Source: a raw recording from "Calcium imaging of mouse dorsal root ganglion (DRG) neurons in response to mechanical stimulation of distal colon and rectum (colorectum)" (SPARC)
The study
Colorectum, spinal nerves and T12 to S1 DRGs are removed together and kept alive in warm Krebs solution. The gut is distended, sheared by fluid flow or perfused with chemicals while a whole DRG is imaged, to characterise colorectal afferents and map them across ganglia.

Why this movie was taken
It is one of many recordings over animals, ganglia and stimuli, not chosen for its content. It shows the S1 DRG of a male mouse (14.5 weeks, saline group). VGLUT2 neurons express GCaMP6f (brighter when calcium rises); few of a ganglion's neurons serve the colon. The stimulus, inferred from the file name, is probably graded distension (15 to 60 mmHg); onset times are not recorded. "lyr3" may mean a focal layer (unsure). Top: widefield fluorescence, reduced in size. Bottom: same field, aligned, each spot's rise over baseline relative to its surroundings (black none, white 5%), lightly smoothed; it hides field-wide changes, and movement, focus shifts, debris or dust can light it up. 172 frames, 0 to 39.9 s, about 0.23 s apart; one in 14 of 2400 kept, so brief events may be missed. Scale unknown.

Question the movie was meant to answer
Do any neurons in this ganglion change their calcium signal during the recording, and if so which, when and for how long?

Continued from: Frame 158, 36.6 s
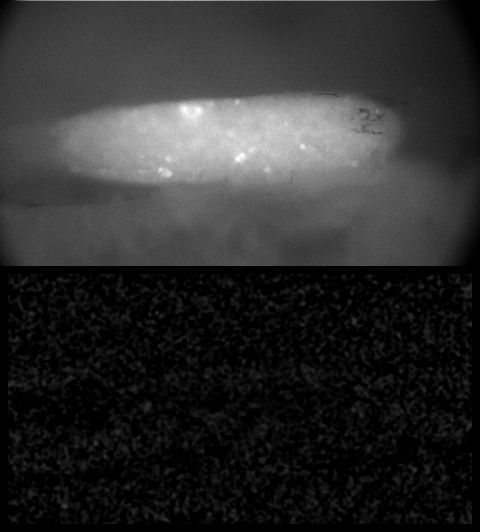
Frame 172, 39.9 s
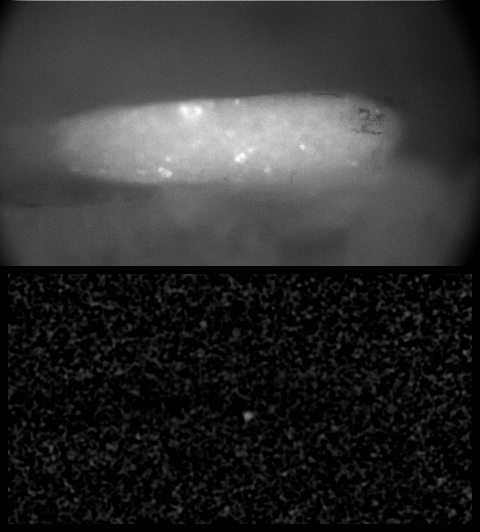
The ganglion's long silence ends with two small, separate responses instead of another joint bout. The inner neighbour of the tapered-end neuron, faint at 36.6 s, is clearest at about 37.1 s, roughly 2% above rest, and back in the noise by 38.0 s. A brief burst of few spikes, quickly cleared, would fit. The ganglion moves slightly in the same second, so movement may contribute, though this soma is not bright at rest.

A compact signal then appears within the central cluster, absent at 38.7 s, rising from about 39.2 s and moderate at 39.4 and 39.9 s. It is at the cluster neuron's place, so that cell is probably taking in calcium again, to about 4% above rest, half its earlier peak. The other bright somata and the borders do not glow with it, so tissue movement explains it poorly.

No sharp jump of the ganglion opens either response, and each cell acts alone, which suggests spontaneous firing rather than a new distension step. In other recordings of this ganglion the cluster neuron is also active before the first step or long after the stimulus, so it probably fires on its own at times. The recording stops before its response ends, so its duration is unknown.

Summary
Sensory neurons in the S1 ganglion receive spikes along their peripheral axons. Calcium probably enters the soma through voltage-gated channels, brightens GCaMP6f, and is cleared when firing stops. The ganglion was quiet until one soma near the lower margin responded from 4.2 s. The cluster neuron, the middle neuron and the tapered-end neuron followed by 7.0 s.

The whole ganglion shifts slightly at about 3.5, 10.0, 16.6 and 23.1 s, and again at 8.6, 15.2, 21.7 and 28.0 s. This marks four periods of about 5 s, matching the 5 s distension steps (15, 30, 45, 60 mmHg) of the published preparation (PMC6513768). The gut probably tugs on its nerves as it is filled and released. Groups of neurons brighten within about half a second of the last three starts, and several dim at every release. The inner neighbour of the tapered-end neuron joins clearly from the second step, the near neighbour only from the third, and all but the first neuron are strongly active in the fourth. The quiet after 28.7 s, apart from the cluster neuron's slow fade and two late single-cell responses, fits the end of the series.

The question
Yes: at least six neurons changed their calcium signal. The first neuron was active from 4.2 to about 10 s, with brief flares at 10.3 to 11.4, 16.8 to 17.5 and 23.3 to 23.8 s. The cluster neuron was active from 6.3 to about 20 s, 23.6 to 33 s and from 39.2 s to the end. The tapered-end neuron was active at 7.0 to 9.3, 10.3 to 11.7, 12.4 to 15.9, 16.6 to 22.6 and 23.1 to 28.5 s. The inner neighbour was active at 10.3 to 15.3, 16.8 to 22.4 and 23.1 to 29.2 s, and weakly at 36.4 to 37.8 s. The near neighbour was active at 16.6 to 22.4 and 23.1 to 29.2 s, and the middle neuron at 6.5 to 9.6, 11.9 to 13.8, 20.8 to 22.2 and 24.5 to 28.9 s. The frames at 8.9, 10.5, 18.0, 25.2 and 39.9 s show this. The movie answers which, when and how long clearly for strong responses and partly for weak ones and the broad patch. It gives the stimulus timing only indirectly, through the tissue shifts.

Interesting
1. Recruitment widens from step to step: the near neighbour is silent in the first two steps, and the middle neuron joins about four seconds into the third but 1.4 s into the fourth. If pressures ascend, this fits a spread of thresholds, including high-threshold stretch afferents. In another distension recording of this ganglion the near neighbour again responds strongly only to the fourth step. I am fairly sure of the pattern and moderately sure of distension as the cause. Recorded pressure, with steps in random order, would test it.

2. The cluster neuron fades with a time constant of about two to four seconds, against roughly half a second in the tapered-end, near-neighbour and middle neurons. It also outlasts the first release and fires again at the end, and in other recordings of this ganglion it is active outside the stimulus. It could have slower clearance, a larger load or ongoing firing. The difference is clear; its cause is not. Matched electrical spike trains would test it.

3. The first neuron holds its calcium high for over three seconds in the first step, then gives only a brief flare at each later onset. Its ending may desensitise and keep only an onset response, or the stretch may have moved off its receptive field. I am fairly sure of the pattern and have low confidence in either cause. Repeating identical steps with long rests, and probing receptive fields locally, would distinguish them.

